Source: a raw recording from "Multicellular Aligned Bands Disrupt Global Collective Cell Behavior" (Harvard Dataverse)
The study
The authors confine primary pig aortic valve interstitial cells to microcontact-printed circular collagen islands, nominally 400 µm across, on polyacrylamide gels of about 20 kPa, and study collective cell behaviour, including by daily imaging, time-lapse and calcium depletion.

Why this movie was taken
It is one of several 24 h time-lapses of untreated islands, a separate experiment from the daily series; the same island number elsewhere need not mean the same island. Cell type is inferred from the paper, as the files are unlabelled. One panel, one island. Grey is phase contrast. Red is the authors' overlay, inferred to be propidium iodide (dead-cell nuclei), applied at the start according to the paper; its brightness is uncalibrated and changes across the experiment, so fading does not show recovery or clearance. 50 frames; no clock or scale is recorded. About 30 min per frame (about 24.5 h in all) and about 1 µm per pixel are inferred. Culture age at the start is unknown; no stimulus is recorded. The crop follows the island; any black margins are outside the camera field. Abrupt whole-frame focus or shading changes are artefacts. Grey was divided by each frame's median.

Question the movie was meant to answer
How do the arrangement, shape and movement of cells on a confined island change over about a day, if at all, and where does any red signal appear?

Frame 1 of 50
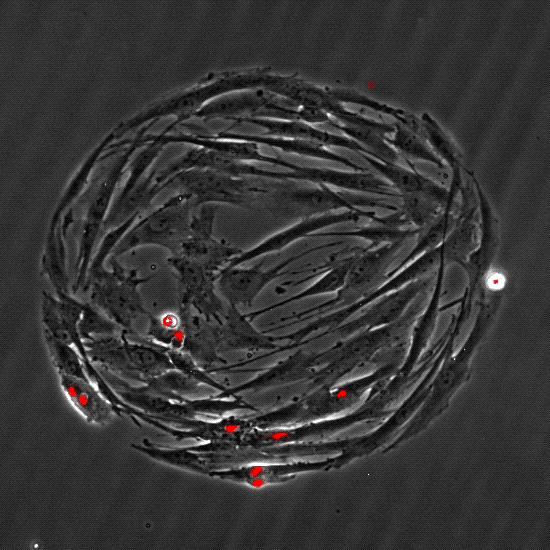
Valvular interstitial cells, the fibroblast-like cells that maintain aortic valve matrix, are held here on a collagen disc on a soft gel. They grip the collagen through integrin adhesions, pull on it with actomyosin, and in other work also pull on one another through cadherin junctions. Because they have little to adhere to beyond the disc, its boundary constrains how they spread and align. The movie asks whether such an untreated community holds its arrangement for a day, and where cells die.

The island is already populated and patterned. Rim cells are long spindles lying along the circumference, probably because stress fibres and elongation follow an edge they cannot cross. Interior cells are less uniform: broad, thinly spread cells sit left of centre, while oblique spindles and fine processes run toward the right side, where several cell directions converge. Bare substrate remains between them, so the layer is not confluent and interior cells have room to move or spread.

Propidium iodide, which enters cells with ruptured membranes, marks about ten spots, mostly in the lower half and at its rim, plus a rounded cell at the right margin and rounded material in the left interior. These deaths precede filming, so their cause is unknown; rim tension or seeding damage are both possible. One frame cannot show motion.

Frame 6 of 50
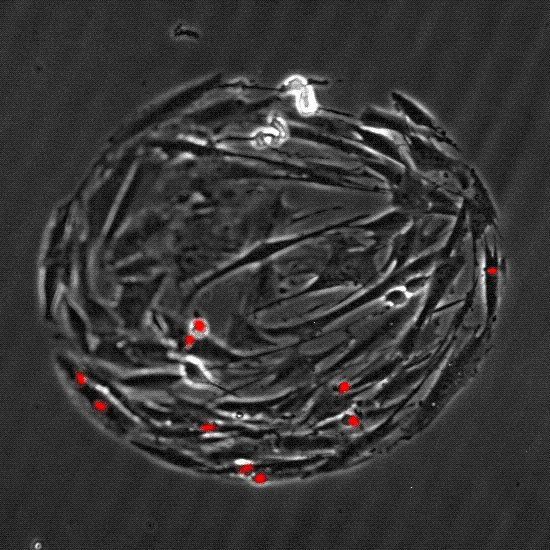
The cells keep turning over their adhesions while the circumferential layout survives about 2.5 h. The rounded cell at the right margin flattens within one frame and becomes a spindle along the rim, still carrying its red spot. Spreading needs working integrin adhesions and actin, so I correct my earlier reading: red here does not by itself prove that a cell is dead. In the same first half hour, one lower red mark disappears and another appears about 70 µm farther along the lower arc; loose dead material swept there or a fresh mark would look alike. Two red-marked nuclei at the lower-left rim also move apart as their region elongates into the edge gap; they could be sister cells, but no division was seen.

In the interior, a broad cell extends a thin sheet into the upper central gap while the central spindle straightens, probably under its own actomyosin tension.

Late and abruptly, two upper cells contract into refractile bodies tethered by thin strands, leaving the rim sparse there. Neither shows red. Mitotic rounding would leave such retraction fibres, but their curled shapes also fit adhesion failure or early death; respreading or daughter cells would decide.

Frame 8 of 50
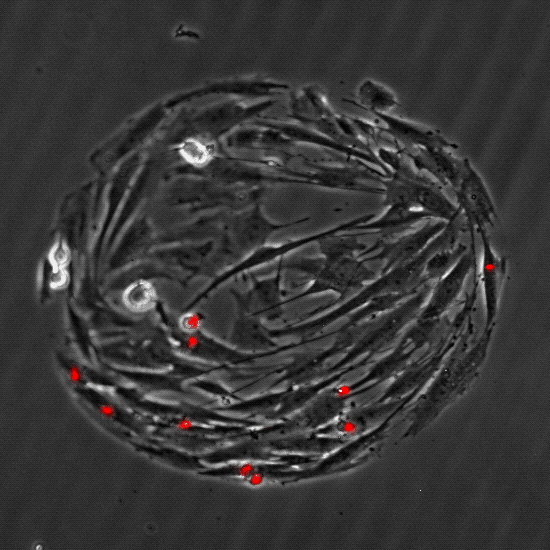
Several cells are going through brief cycles of letting go and respreading, most likely mitosis. Both upper cells that had rounded at the last note flatten again within an hour, the inner one first and the rim one later, and neither takes up propidium iodide. That argues against my suggestion of early death, though I cannot trace daughters with confidence.

Meanwhile a two-lobed body appears on the upper right and respreads by the next frame. A broad interior cell on the left draws in and becomes a sphere, another cell rounds at upper left, and a left-rim spindle becomes a figure-eight, as a cell pinching in cytokinesis would. No chromosomes are visible, so contraction without division remains possible.

The thin sheet that had entered the upper gap pulls back to a concave edge, leaving a fine process, as a margin under tension would. The lower-left red nuclei separate further, and no clear new red spot appears. Rim alignment largely persists while individual cells repeatedly release and regrip.

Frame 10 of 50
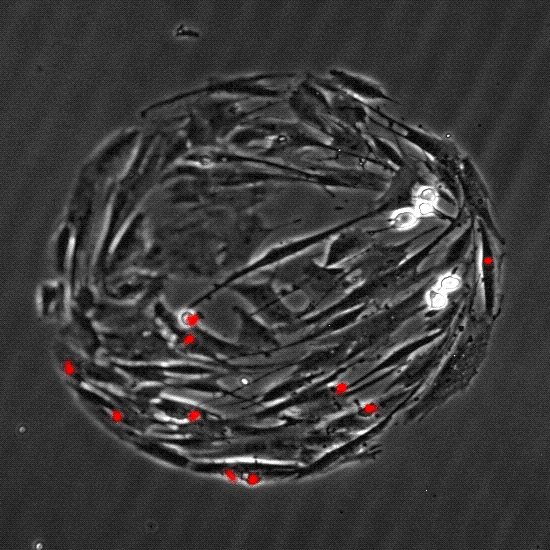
Cell division now looks well supported on the right side. One interior spindle swells into a bright lens and, half an hour later, is two touching rounded lobes; a cell at the convergence of the interior spindles rounds first and then gives way to two small bodies side by side. Rounding followed by pairing is what cortical actomyosin would produce, first rounding the cell and then closing a cleavage furrow. A third refractile cell beside the upper pair has only rounded, so its fate is open. None carries propidium iodide.

The earlier left-side cells flatten as these begin, so refractility moves from cell to cell rather than marking a lasting injury. Rim order also rebuilds locally: the compact cell at the upper-right edge elongates into a tangential spindle, probably by following the adhesive boundary.

No new red spot appears, but the lower-right one shifts toward the rim at the right and the lower-left pair separates further. They may be live cells' nuclei or dead material carried by neighbours.

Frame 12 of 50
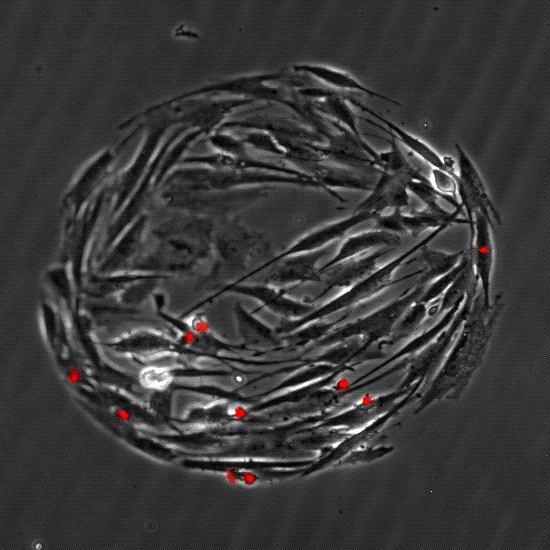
The proposed divisions on the right now end in rapid respreading, as cells rebuild adhesions and leave the rounded state. Both refractile pairs flatten within half an hour and take on the slant of neighbouring spindles, so they reseed the existing alignment. The third rounded cell flattens too, without a visible split.

Rounding moves on: a lower-left interior cell becomes a sphere, a lobed refractile body lies farther left half an hour later, and a tapered cell swells at the upper-right rim. At the left rim, the compact body gives way to two flattened cells, possibly daughters of the earlier figure-eight.

As the lower-left sphere forms, a propidium iodide spot shifts well to its side and then farther along. The sphere is unmarked, which favours dead material being pushed or carried.

Several rim cells and spots also shift counterclockwise, though the bottom pair does not. That may be early collective circulation, which confined cells show in other systems, but the interval is short.

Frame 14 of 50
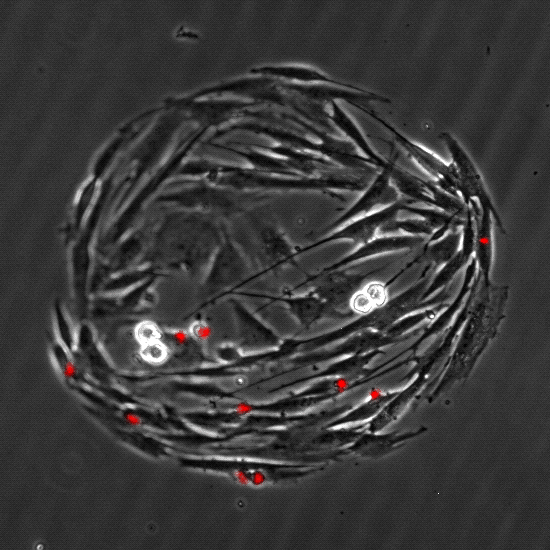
Mitosis continues alongside a clearer drift of the rim. A lower-left interior spindle becomes a sphere and, half an hour later, two touching lobes; an interior cell toward the right does the same. That repeated timing fits cortical rounding followed by a cleavage furrow, and neither pair takes up propidium iodide. An upper-left rim cell also rounds, then flattens within half an hour into two slender tangential outlines, possibly daughters. The earlier lobed body's fate is unclear, because another irregular refractile body appears nearby.

The upper rim spindle advances leftward, the upper-right rim cells move upward, and a lower-right process extends along the edge, all counterclockwise. The bottom red pair now joins them, which strengthens my suggestion of circulation; migrating cells following the boundary could drive it. However, the leftmost red spot moves slightly against the flow, so rotation is not rigid.

No new red spot appears. The two interior spots separate beside the dividing pair, perhaps carried by neighbours.

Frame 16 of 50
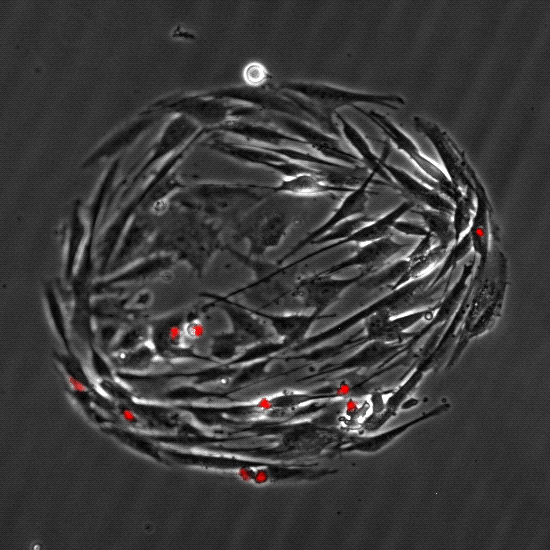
The two divided pairs reattach and flatten within half an hour, supporting completed division, although their daughters soon blend into neighbouring cells. The cycle continues elsewhere: an interior cell near the right-hand convergence rounds, then spreads just as fast, with no clear pair seen. Late in the interval, the topmost rim spindle disappears as a sphere appears at its place on the outer edge, and an upper interior spindle swells around its nucleus. Both could be entering mitosis, but the sphere could also be a detaching cell.

In the lower-right interior, about 50 µm inside the rim, a cell retracts into a ragged, blebbed mass that persists half an hour later, unlike the smooth dividing cells. This may be early death or failed adhesion. It takes up no new propidium iodide; a nearby existing spot moves toward it, clockwise.

Most rim cells still drift counterclockwise: the lower-right process advances and the leftmost spot reverses to join, stretching along the edge. Boundary-guided migration remains likely, with local contraction disrupting it.

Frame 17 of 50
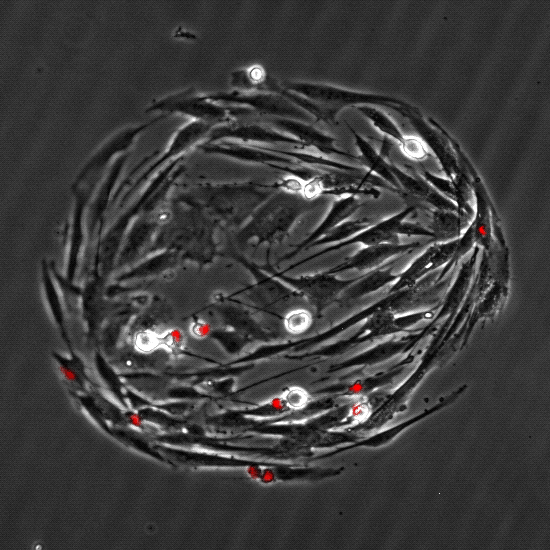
Mitotic entry now clusters: within half an hour, spindles at the upper right, centre and lower interior all round into smooth spheres. The upper and central ones keep thin tethers to the substrate or neighbours, as retraction fibres do. Four or so cells are too few to tell synchrony from chance. The upper interior spindle that had swollen now forms two touching lobes between its old processes, which strengthens the case for cytokinesis.

On the left, a large sphere joined by a neck to a smaller lobe is more ambiguous; a propidium iodide spot lies on that lobe, so contraction against dead material is possible. Another spot sits beside the lower sphere, not within it. The ragged lower-right mass compacts, with the existing spot now overlapping it, so its fate remains open. The topmost sphere stays attached beside a small flattened patch, perhaps starting to respread.

The lower rim process and most spots keep moving counterclockwise, but the leftmost spot reverses again. No new red appears.

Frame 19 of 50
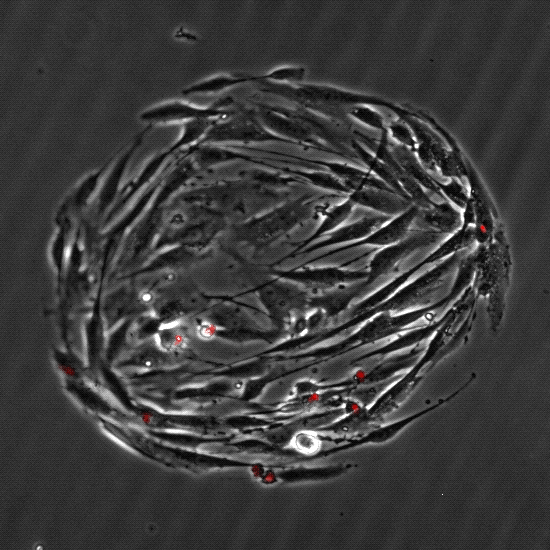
The clustered rounding now ends as divisions. The topmost sphere does not detach: within half an hour it is two slender bodies joined by a thin bridge along the rim, as sister cells would be before abscission. The upper-right sphere splits into two touching lobes that then flatten, and the central one gives way to two small bodies regaining dark, spread outlines. The lower sphere flattens without a clear pair. An upper-left cell rounds and respreads within the hour, and late on a lower interior cell rounds. None takes up new propidium iodide.

The left figure becomes three-lobed, then spreads with an existing red spot over one part, so dead material may be stuck to a dividing cell. The ragged lower-right mass has shrunk around its spot; its fate remains unclear.

Circulation looks less coherent than I suggested. Bottom cells and spots continue counterclockwise, but a left-rim spindle appears to climb clockwise toward cells descending from above, and the right-margin cell extends clockwise too. Probably each cell follows the edge with its own polarity.

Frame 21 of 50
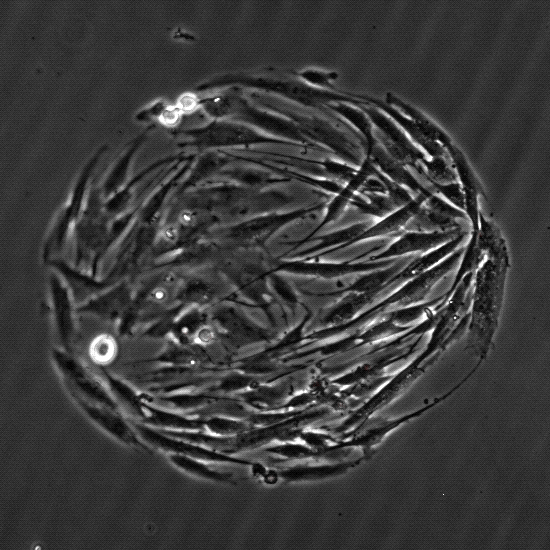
Division continues, now with a clear sequence at the rim: an upper-left tangential spindle rounds into a sphere and, half an hour later, is two touching spheres lined up along the edge. In other cells, tension and retraction fibres can orient the spindle along the former long axis, so this division probably keeps both daughters on the rim. The lower interior sphere becomes lobed, then flattens among its neighbours, perhaps as two cells. Near the left rim a spindle shortens and a smooth sphere appears in its place, exposing bare substrate; mitotic entry is likely but unresolved.

The top sisters lose their visible bridge, and one moves clockwise, consistent with abscission and independent polarity. On the right, a broad sheet spreads clockwise along the edge until it seems to meet the long process extending counterclockwise, further weakening island-wide rotation.

Propidium iodide nearly vanishes everywhere, yet the marked bodies at the bottom rim remain, so this is signal loss, not clearance, and new deaths could now go undetected.

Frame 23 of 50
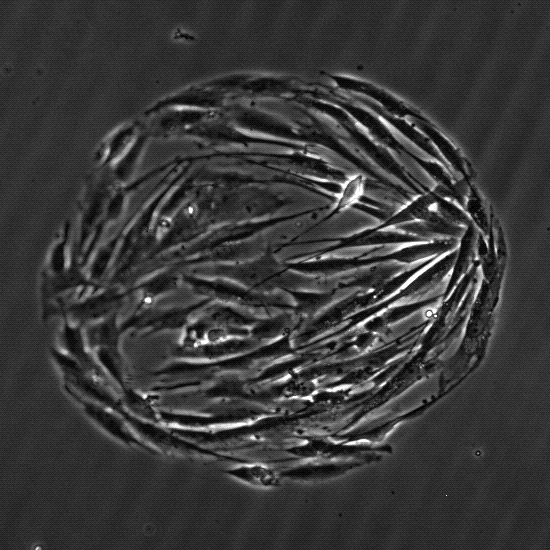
Three divisions now resolve quickly and a new one may be starting. The paired upper-left rim cells flatten within half an hour and settle at successive positions along the edge, as expected if a tangential division keeps both sisters on the rim. The left sphere also flattens, where two dark cells now border the bare substrate, so division is likely. On the right, an interior cell becomes a touching pair and respreads, all within the hour.

A long spindle lying across the upper-right bundle first loses its upper process, then shortens into a refractile diamond still holding its lower process. Mitotic entry is likely, but failed adhesion at one end would look similar.

Rim polarity stays mixed. The upper sister elongates clockwise and the right-margin cell briefly blunts, then spreads a thin sheet clockwise into the edge gap. At the bottom, a spindle slides counterclockwise until it overlaps the previously red-marked bodies; whether it binds or engulfs them is unclear. Propidium iodide remains uninformative.

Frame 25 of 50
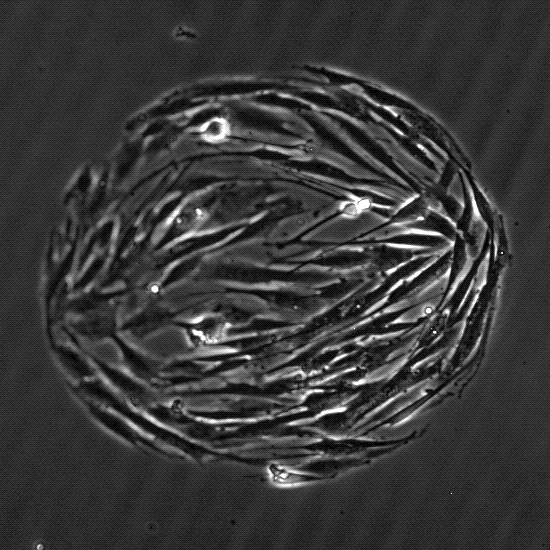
The contracting cell in the upper-right bundle completes the sequence expected of mitosis: its diamond becomes two touching lobes within half an hour, which resolves my doubt in favour of cytokinesis over failed adhesion. The pair then swings toward the slant of the surviving lower process. That process thickens and stays attached to one daughter, so it probably pulls the pair and guides respreading along the mother's old axis. Late on, an upper-left interior cell rounds into a sphere holding a long thin tether, a likely new mitotic entry.

Counterclockwise drift revives along much of the rim. The top spindle's tip advances, the upper-left cells slide down and leave a notch behind them, and the lower-right spindle extends along the edge. The notch suggests that neighbours migrate at different speeds, rather than the layer turning as a sheet.

At the bottom, the formerly red-marked bodies move counterclockwise with the overlapping cell, which shortens and becomes refractile. It may be carrying dead material or failing itself; propidium iodide cannot decide.

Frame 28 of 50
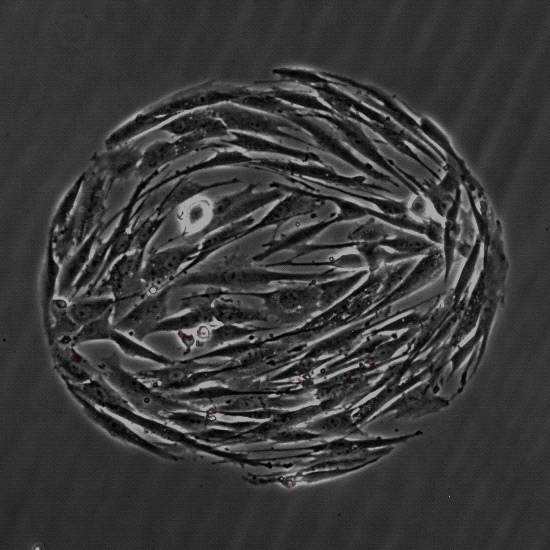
Division keeps running ahead of any lasting change in layout. The upper-left interior sphere gives way within half an hour to two narrow bodies still strung along its tether, then flattens, so it probably divided. The upper-right sisters separate along the mother's lower process: one elongates down it first, the other flattens half an hour later, which supports my idea that the retained process guides respreading. By the end, a broad left interior cell and a spindle at the right-hand convergence have rounded, the latter still tapering to an attachment. Both are probably entering mitosis.

Counterclockwise migration continues along the top and upper-left rim, where the spindle tips advance and cells spread across the notch, showing the edge can repair local gaps. The shortened bottom cell flattens again into long tangential spindles, so its failure is unlikely; the marked body moves with it.

Propidium iodide returns faintly at previously marked sites, confirming that its disappearance was not clearance. The sharper granules and nuclei reflect refocusing.

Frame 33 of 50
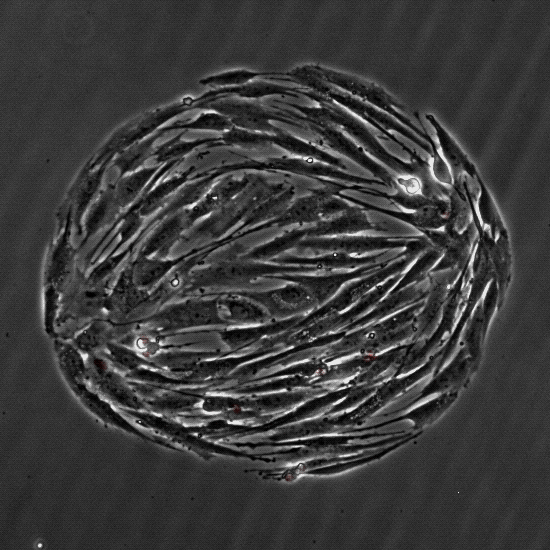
Division adds cells that settle into the existing alignment, so the island packs tighter without changing its plan. The broad left interior sphere becomes an irregular lobed body within half an hour and then spreads back thinly, probably as two cells. Beside a lower-left red spot, a spindle rounds into an unmarked sphere, splits into two touching lobes half an hour later and flattens within the next hour. Two rounded cells near the right-hand convergence respread without a clear pair, and another there is refractile at the end.

Bare gaps narrow at the left and lower-right edges, leaving most spindles arching between two opposite convergences. Spindle-shaped cells confined in discs elsewhere form two such orientation defects [PMC8767198].

Movement is split: the top spindle and several lower spots advance counterclockwise, but the interior red-marked pair travels toward the left convergence and the bottom marked body stalls. Neighbours probably slide both ways along a shared axis. A faint mark at the right convergence persists throughout the interval; it is probably the old right-rim mark carried inward, not a new death, although the earlier signal gap breaks the track.

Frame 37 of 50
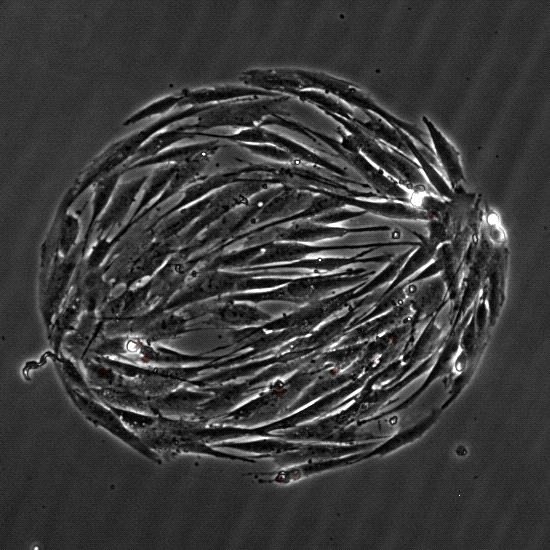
The right convergence tightens into a dense hub. Spindles narrow into it and wedges of bare substrate open between their tips, probably because neighbours pull on a shared anchorage; the earlier closing of gaps is therefore not uniform. Beside the hub, the refractile cell stays rounded and becomes more compact over 2 h, where the dividing cells took about one. Mitotic arrest or early death with extrusion fits better than normal division. It carries no propidium iodide mark of its own; the faint mark about 25 µm away was already in the hub before it rounded.

Division continues at the right rim. One cell rounds and mostly flattens within half an hour, leaving a small refractile body; another rounds next to the hub, notching the edge, then forms two touching lobes.

The top spindles and several lower marked spots move counterclockwise. The interior pair that had travelled left now stalls beside the left convergence, and the bottom body also barely moves, so cells there are held while others slide past. A curled strand appears abruptly outside the left convergence and persists; it could be peeled cell material or attached debris.

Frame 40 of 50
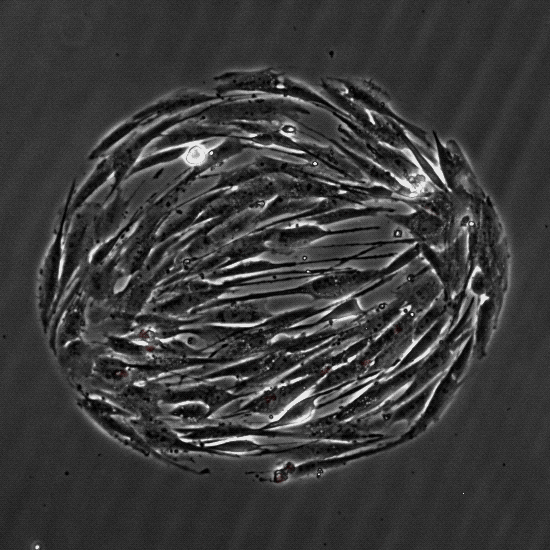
The right rim repairs itself while a cell beside the hub fails. The paired rim cells flatten within half an hour, completing the probable division; cells spread over their notch, and one edge spindle extends clockwise. The long-rounded neighbour instead becomes ragged, then lobed, then a granular cluster. That now favours apoptotic blebbing and fragmentation over mitotic arrest. It stays free of propidium iodide, since the only mark nearby is the old one inside a spread hub cell; early apoptosis with an intact membrane would look like this, though weak dye could also hide uptake. Hub cells keep regripping: a pale lobe swells on its inner side and is gone half an hour later, leaving dark processes and flatter cells.

A smooth sphere forms abruptly in the upper-left interior, probably a new mitotic entry.

The top, upper-left and lower-left rim tips advance counterclockwise. Inside, marked bodies near the left convergence move right while several central ones move left, supporting bidirectional sliding, and the left interior gap closes. The curled strand disappears last, so it was probably loosely held debris or shed cell material.

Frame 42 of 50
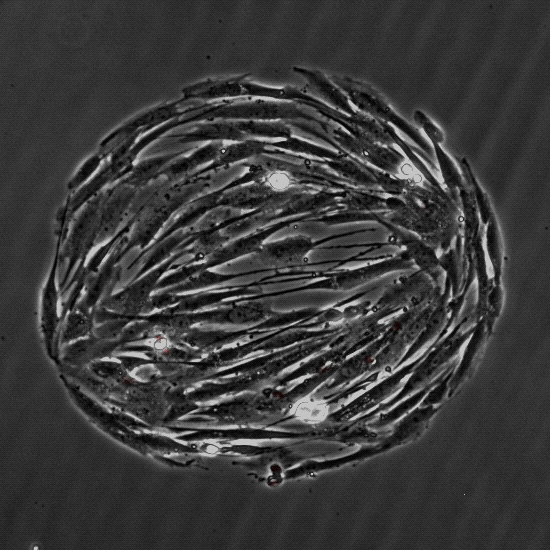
A new cluster of mitoses passes through the established pattern. In the right interior, an angular spindle rounds within half an hour and then becomes two spread, touching bodies along its old axis, strong evidence for division. The upper-left sphere shrinks to unequal lobes, then flattens. In the lower interior, a spindle rounds and broadens while still tethered, probably nearing cytokinesis; an upper-central spindle draws in and rounds last, so its fate is open. None takes up new propidium iodide.

The fragmenting cell beside the hub resolves into small, smooth spheres that persist at least half an hour. Apoptotic bodies still fit, but a delayed, abnormal division is possible.

Top and upper-right rim tips advance counterclockwise, and the right-rim spindle's upper tip does too as it lengthens. The lower-right edge and the bottom marked body instead shift slightly clockwise, so the rim as a whole barely circulates. Spindles also taper sharply into the left convergence, notching the edge, probably by pulling on a shared anchorage. Local turnover and sliding thus leave the two-convergence layout intact.

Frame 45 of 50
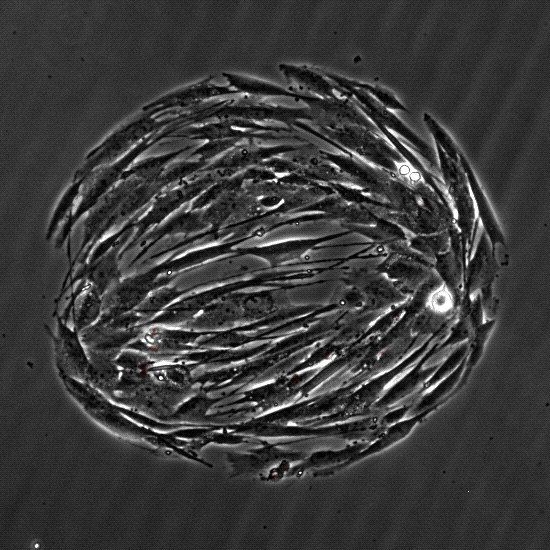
The rim now shears unevenly, with little net circulation. Top and upper-right spindles advance counterclockwise with tapered leading tips, upper-left cells slide down, and the left-rim spindle slips past its convergence, while the lower-right edge makes no clear net advance and averages slightly clockwise. Overlapping tips make the edge serrated, and notches open beside both convergences, so boundary-following cells probably outpace their neighbours. The right-rim spindle joins the counterclockwise advance: its upper tip moves about 55 µm in 1.5 h while its tail stays behind. Several lower interior marked spots move right along the spindle axis while the left pair shifts left, so the disc does not rotate rigidly.

The upper-central sphere becomes lobed within half an hour, then flattens, which supports division; the lower sphere respreads without a clear pair. Late on, a tethered sphere rounds at the right hub, probably entering mitosis.

The small spheres beside the hub persist unspread for another 1.5 h, favouring apoptotic bodies over delayed daughters. They carry no visible propidium iodide; the faint mark nearby lies in a spread hub cell. In the central gap, a hub cell spreads a thin sheet inward, partly filling it.

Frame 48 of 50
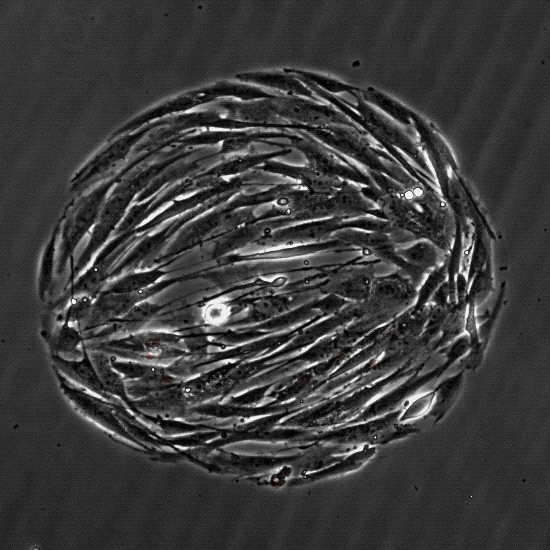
Division turns over quickly while the rim closes its own gaps. The tethered sphere at the right hub becomes two touching lobes within half an hour, then flattens into the converging spindles by the end, so my mitotic reading holds. Late on, a smooth sphere appears in the left-central interior and a lower-right rim spindle contracts into a refractile diamond. Both are probably entering mitosis, though neither has split.

Counterclockwise migration continues along the top and upper-left edges. The upper-right spindle's tip advances and fills the notch ahead of it, making the upper edge smoother, and cells also close the gap at the bottom. New notches remain at lower right, so this is local repair by neighbours moving at different speeds.

Hub cells spread broadly over more of the central gap. The two small spheres beside them shift slightly but stay unspread, further favouring apoptotic bodies. Existing propidium iodide spots move in mixed directions, without a clear new one.

